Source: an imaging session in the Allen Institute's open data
# A motor cortex that kept its burst when the rule was reversed

For 21 minutes of task time, the upper layers of one mouse's motor cortex worked against the machine they were wired to. Their activity controlled a water spout. As the spout came near, the cells produced a broad burst lasting about a second, and the spout then stalled. The experimenters reversed the sign of the connection and reset its threshold. The same kind of burst now sped the spout forward, and success jumped from 23% to 97%.

That looks like very fast learning, but the cells never reversed their pattern. The new setting moved the spout even between bursts, and movement of the brain itself probably helped. The burst came earlier once the task was easy, ended when the mouse drank, and faded when she stopped drinking altogether. Its length changed with the rule, but under either rule it accompanied her pursuit of water.

## The circuit and the task

The cells are excitatory neurons of primary motor cortex in an 11-month-old female mouse. They lie about 125 µm deep, near the top of layer 2/3, a layer that combines sensory and long-range input and passes it to the deeper cells that command movement. They make the calcium indicator jGCaMP8s, which brightens when they fire, and were imaged about 19 times a second. Of 239 outlined cells, 223 remained once incomplete traces and likely duplicates were set aside.

The mouse sat head-fixed in a tube. Each trial began with the spout withdrawing and a tone sounding. Whenever a readout of cortical fluorescence exceeded a threshold, the spout stepped towards her, after a delay of 0.3–0.5 s and faster for a higher readout. If it covered 10 mm within 10 s, a lick released water. The next trial then waited for the readout to dip below threshold. I use "drive" for how often the readout exceeded threshold, on a scale where 100% means continuously.

In the published version of this task, a single neuron controls the spout. Mice improve within tens of trials, and that neuron changes more than its neighbours (Daie and colleagues, bioRxiv, 2026). Here the readout drew on the whole population, apparently with a mixture of positive and negative weights. After three minutes of rest came 109 completed trials with the original sign, 70 with the sign reversed and 58 with it restored. The threshold was eased once during the first block and reset at each change of sign. The weights were not saved, but estimates from the spout's commands support the reversal: they correlate at about +0.3 between runs of the same sign, and at −0.3 to −0.5 between runs of opposite sign.

Everything measured below comes from this one session. Neural measures for the restored block mostly use its first 35 trials, before the mouse began to give up. Her earlier training is unknown, and no video shows what her body did.

## 1. The population bursts as a whole, while large single-cell events are rare

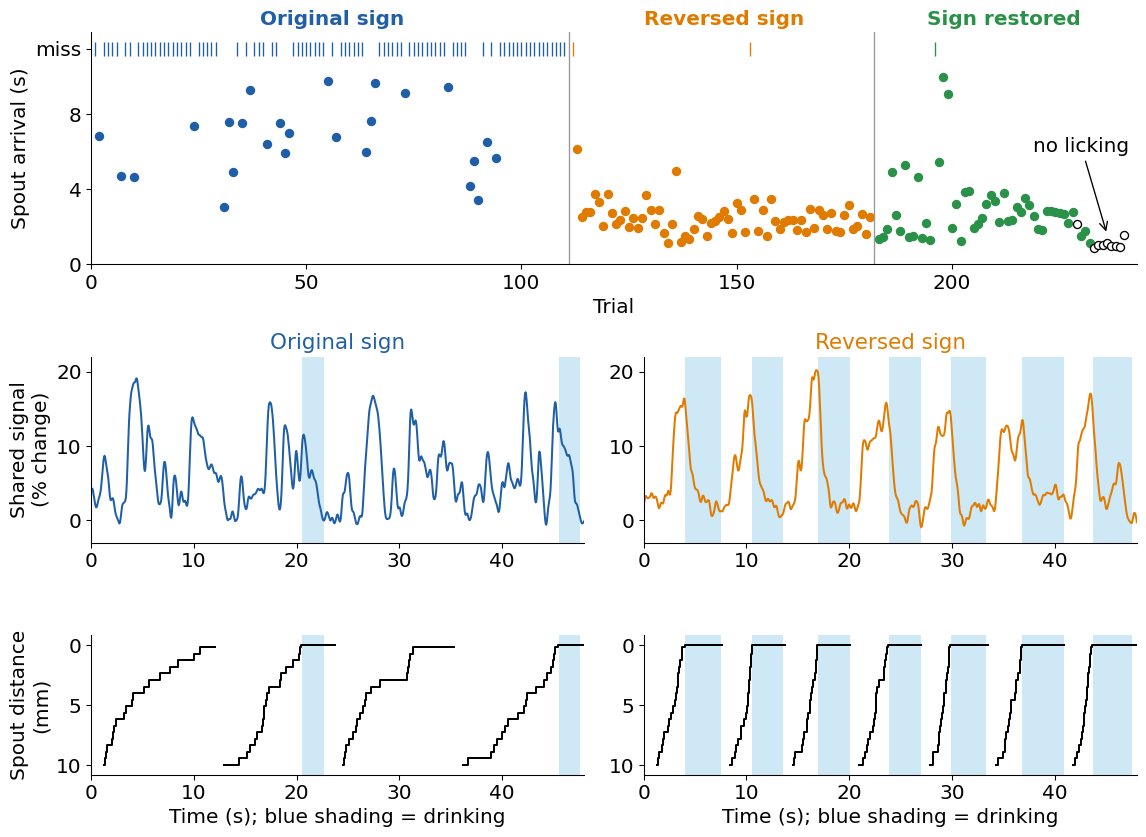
The dominant event in this patch of cortex was a brightening of nearly everything at once. I call the average across cells the shared signal, and give it as a percentage above a slowly moving baseline. A typical burst raised it by 12% and, under the original sign, lasted 1.0 s. Bursts came 9–11 times a minute while the mouse worked, against 3 smaller ones a minute at rest. One common pattern carried 27–30% of the cells' variance during work and 17% at rest, and about 95% of cells followed it in the same direction.

The burst barely tired over seconds. One arriving within 3 s of the last reached 12.4%, against 13.5% after a pause of more than 6 s.

Much of this glow probably comes from neuropil, the mesh of axons and dendrites around each cell body, which could not be subtracted. Large calcium transients belonging to a single cell were rare, although noise would hide weaker firing. About 100 cells produced ten or more in 42 minutes, and the median among those was about one every two minutes. These transients were three times as frequent when the shared signal was in its highest fifth as in its lowest, so the burst does include local firing.

Bursts were closely tied to movement. The brain's position accounted for little of the shared signal at the same moment, but its position about a second later accounted for 22–46% of the variance. That order, and the brightening of nearly all cells together, suggest real activity that accompanies a body movement rather than cells sliding in and out of view.

One possible arrangement is a broad input that reaches most of the local tissue and pushes a few cells at a time into strong firing. The glow could also come from the local cells' own branches.

## 2. The nearing spout drew a burst, and the spout then stalled

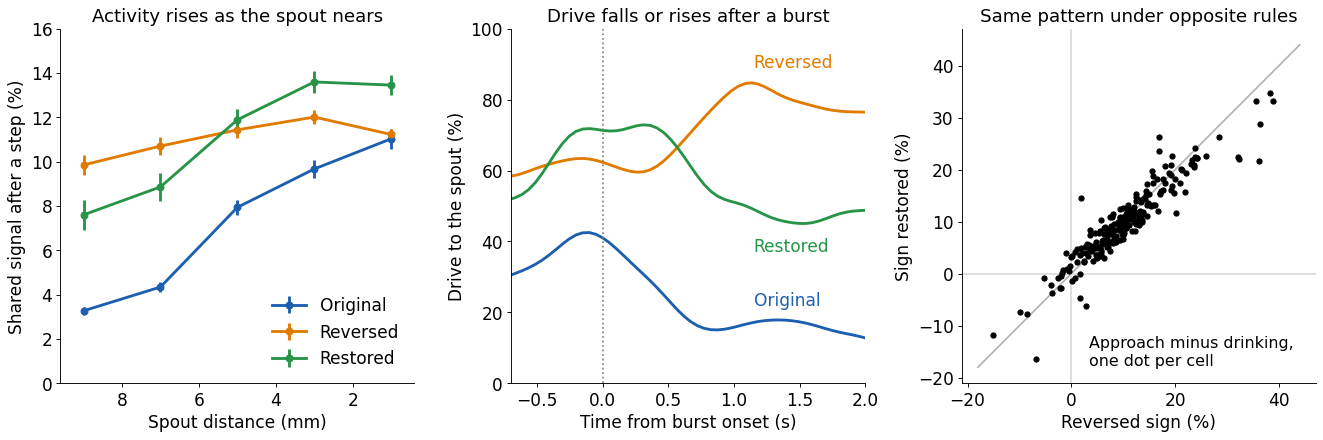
Under the original sign, activity depended steeply on where the spout was. After a step taken 8–10 mm from the goal, the shared signal stood at 3.5%. After a step within the last 2 mm, it stood at 11.2%. Near exceeded far in 52 of the 55 trials that covered both distances, including 27 of 30 that ended without water. The gradient held both early and late in trials, so elapsed time does not explain it. A step that followed a pause added 3.0 percentage points when the spout was close and 0.6 when it was far.

This response was self-defeating. Across 186 bursts, drive fell from 39% around burst onset to 15% about a second later. At moments with the same starting drive but no burst, it slipped only to 33%. In 30 of the 84 failed trials, the spout got within 2 mm and never arrived.

The circuit did not find a way out. It earned 14 rewards in the first half of these trials and 11 in the second, and the last 16 trials all failed.

My guess is that the burst accompanies a practised reaction to approaching water, such as bracing or reaching. Movement-related activity is widespread in the mouse brain and is strong in motor-associated regions (Wang and colleagues, Nature Neuroscience, 2025). Touch could be the trigger, since in the published task a pole on the spout signals its nearness through the whiskers.

The brake was probably partly mechanical. The brain shifted sideways by a few micrometres after bursts. Over the last 80 trials of the original sign, displacement predicted about 40% of the fluctuation in drive, though less than 10% in the earlier trials. The shared signal predicted about 10% at most. The relation of displacement to drive also flipped with the rule. Allowing for displacement shrank a burst's braking effect from 16 points to 10, so the spout seems to have obeyed tissue movement as well as firing.

## 3. Reversing the rule did not reverse the cells

With the sign reversed, drive rose after a burst from 62% to 82%, against 68% at matched moments without one (52 bursts). The second trial succeeded, and so did 68 of 70 overall. The median journey shortened from 6.8 s to 2.4 s. When the original sign returned, drive again fell after bursts, from 68% to 47%, although this was not clearly more than the fall at matched moments. Yet the spout still arrived on 57 of 58 trials.

Success under two opposite rules did not come from two opposite patterns. Each cell's preference for the spout's approach over drinking was almost identical in the reversed and restored blocks, with a correlation across cells of 0.93. The first block resembled both about equally, at 0.76 and 0.74, although it shared its sign with only one. Stable neuropil and repeated tissue movement will inflate these figures. With shared fluctuations removed, the 100 active cells were less consistent, but their preferences under the two opposite rules still correlated positively, at about 0.6.

The thresholds account for much of the success. The restored threshold was lower than the previous one of that sign by about 60% of the readout's working range. In both easy blocks, drive stayed at 63–65% even while the mouse drank and the population was at its quietest, compared with 10% in the first block. Under the reversed sign, the spout advanced about 5 mm a second during bursts, but still about 1.5 mm a second in quiet moments, enough to arrive in time. Drive collapsed to 5% and 11% on that block's two failed trials. On both, the brain sat 4–5 µm from its usual working position.

Work in monkeys, summarised by Daie and colleagues, finds that motor cortex largely preserves its patterns of co-activity during the first hour with a new readout. This session fits that picture but tests it weakly. After the first block, the circuit had little need to change.

## 4. The burst ends when drinking begins

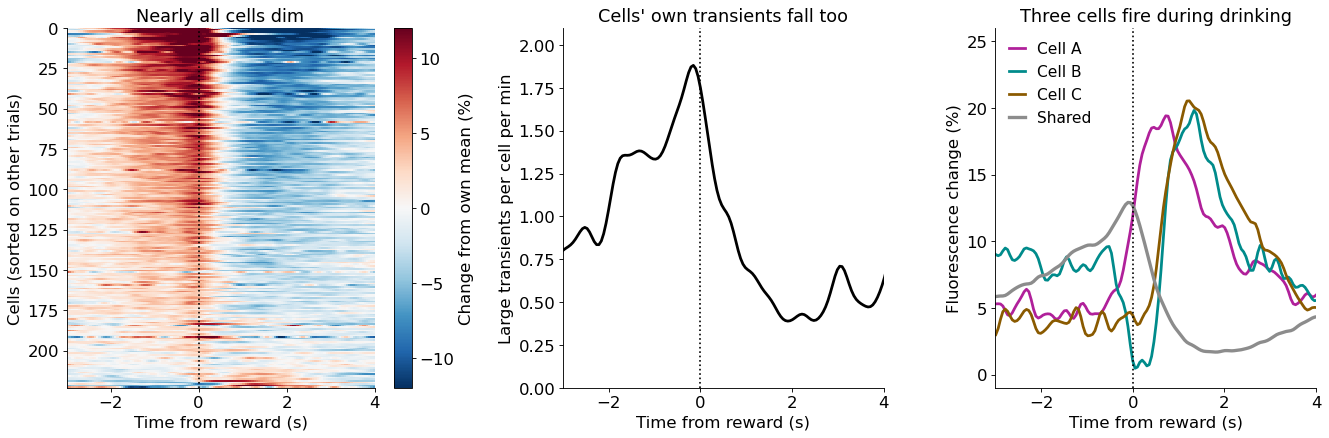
The shared signal peaked within about 0.1 s of the lick that released water and fell halfway to its trough in 0.5 s. Across 127 rewards, 197 of the 223 cells (88%) were reliably dimmer 1–2.5 s after the reward than in the second before it, a count that mostly reflects the shared glow. Only 11 (5%) were brighter. The active cells' own transients also dropped, to about a third of their rate. Not one burst peaked 1–2.5 s after any of the session's rewards, 212 s in all, where the usual rate would have produced about 35.

In the first two blocks the tongue was meanwhile licking about seven times a second, so this patch of motor cortex is not simply active whenever the animal moves. Its activity belongs to getting the water, and largely ends once the water is there.

Some of the fall is just a burst running its course. Activity also dropped in 13 of 16 licking bouts that brought no water. But the trough was deeper after a reward (2.4%) than after a burst with no licking (4.3%). Transients during drinking were about as rare as at other quiet times. The simplest mechanism is therefore that an excitatory input is withdrawn. Added inhibition is possible, but inhibitory cells were not recorded.

Three cells stood out against the fall, rising to about 20% above baseline 0.7–1.3 s after the reward. None was dependable. Cell A in the figure responded to 15 of the 25 scarce early rewards and to about a quarter of the 68 under the reversed sign. Cell B responded to almost none of the early rewards and to roughly a third of the next 102. These selected examples suggest that a few cells are active during drinking. Their apparent turnover could partly reflect drift of the tissue.

## 5. The burst came earlier once the task was easy

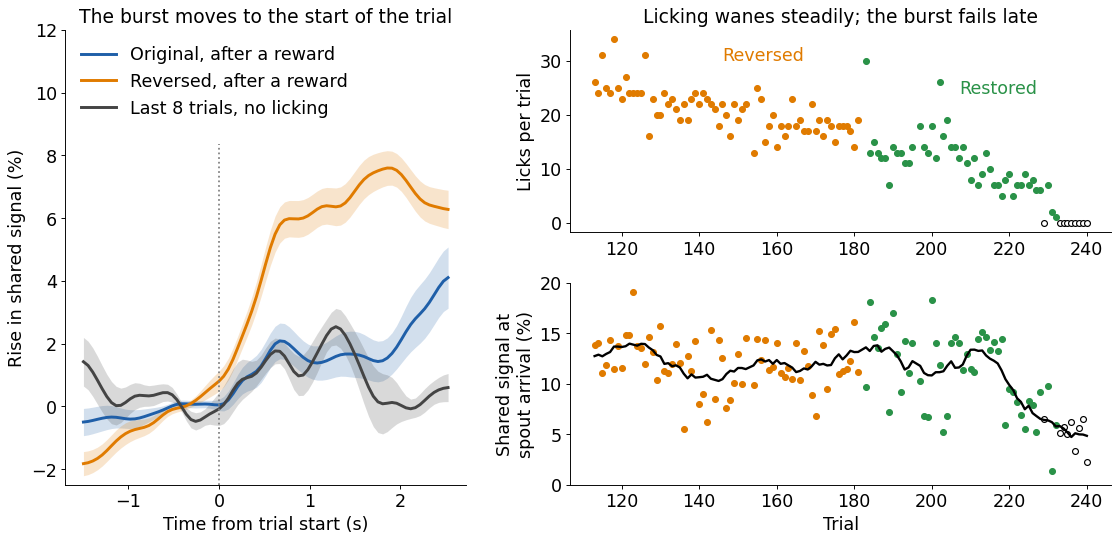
The clearest change in the circuit was in its timing. While water was scarce, the cells mostly waited for the spout to come close. On trials that followed a reward, the shared signal rose only 1.7 percentage points in the period 0.5–1.3 s after the start. Under the reversed sign it rose 6.0 points, and it was already climbing before the trial began.

Distance almost ceased to matter. Activity was already 10% with the spout at its farthest and reached 11–12% near the mouth. Bursts doubled in length, to 2.0 s, and filled most of the journey.

A faster spout is an obvious rival explanation. However, among trials in which it had travelled only 1–3 mm, the rise was still 5.7 points against 1.6. The shift was also quick, reaching 4.6 points within the first ten trials that followed a reward. One result is weaker: in the first 0.4 s, before the spout had much chance to advance, the difference between blocks was only marginal.

Restoring the sign undid part of the change, although water remained plentiful. The early rise persisted at 4.6 points, or 3.3 in the ten trials with matched travel. But bursts shortened again to 1.2 s, and the dependence on distance returned, from 7.6% far away to 13.5% near the mouth. Near exceeded far in 31 of 35 trials, against only 36 of 68 under the reversed sign. The burst was therefore long when it helped and short when it hindered. The mouse may have adjusted, or the loop itself may prolong a burst that brings the spout closer.

A plausible reading of the early rise is that the burst attaches to the earliest event that reliably predicts water. At first only a nearby spout did so, and later the start of the trial was enough. That would be a change in expectation or in the mouse's movements, and would need no rewiring within this patch. But sign, threshold and reward rate changed together, and early bursts may simply have been reinforced while they paid.

## 6. The burst outlasted the licking, then collapsed

Over the first 102 easy rewards, the mouse's licking dwindled from a median of 24 licks per trial to about 12. The cortex did not follow. The shared signal at the spout's arrival was 13.3% in the first twenty of these trials and 12.2% in the last twenty, with no trend.

Then, within about four minutes, the burst gave way. It averaged 8.2% over the next eleven trials. After 141 rewards in all, the mouse stopped licking. On the last eight trials the readout sat above threshold almost continuously, the tone sounded, and the spout reached her in about a second. The shared signal rose only 1.7 points above its pre-trial level, against about 8 when she was working. Bursts fell to 2 a minute, and the common pattern's share of variance fell to 10%.

These trials are a natural control. The tone and an arriving spout were not sufficient to produce the full burst. The mouse probably also kept still, since her brain's second-to-second shifts fell from about 1 µm to 0.4 µm, as at rest. Satiety is the likely cause of the collapse, although fatigue or falling arousal would look the same.

The tissue changed too. During work it had crept about 12 µm along one axis, and by the end it had returned to within 1 µm of its resting position on that axis. It remained about 7 µm away on the other, and had also shifted in depth. Overall brightness returned to its resting level, 5–8% above its average under the first two rules. Posture, blood volume or focus could be responsible. The cortex therefore lost its bursts, but I cannot say that it became less active overall.

## 7. Small groups of cells keep their own schedule

Beneath the shared burst, most active cells were only weakly correlated. Over five-second stretches in the first block, only 24 of 4,950 pairs correlated above 0.3. These partnerships lasted: the same pairs averaged 0.22 in the later blocks. The whole pattern of pairings correlated at about 0.3 between early and late trials, whereas time-shifted traces never exceeded 0.04. Shared input could bind these cells, though some pairs may be parts of one neuron.

One group of four cells, identified in the first block, tended to appear during lapses. Its strongest member fired in episodes lasting 13–63 s during runs of failure. One of the reversed block's two failures came in the middle of a long run of successes. On that trial, three of the four reached their highest activity of the block, once the shared signal was set aside. The strongest member was also active for 18% of the final no-licking period, against 4% of the easy trials.

It was not simply a cell for idleness, because it was active less than 1% of the time during the opening rest, and it stayed quiet through many failures. The brain moved less than usual during its episodes, so it may signal a particular posture or a pause in effort. That is a guess from a few episodes.

## What this says about the circuit

In this mouse, superficial motor cortex expressed one strong, stable pattern that appeared as water approached and ended when drinking began. Its timing shifted within about ten trials, its length changed with the rule, and it faded when she stopped working. Its direction did not yield to 109 trials in which it was counterproductive. Whether the interface looked unlearnable or mastered seems to have depended largely on where the threshold sat, and on how the readout happened to align with that pattern and the tissue movement that came with it.

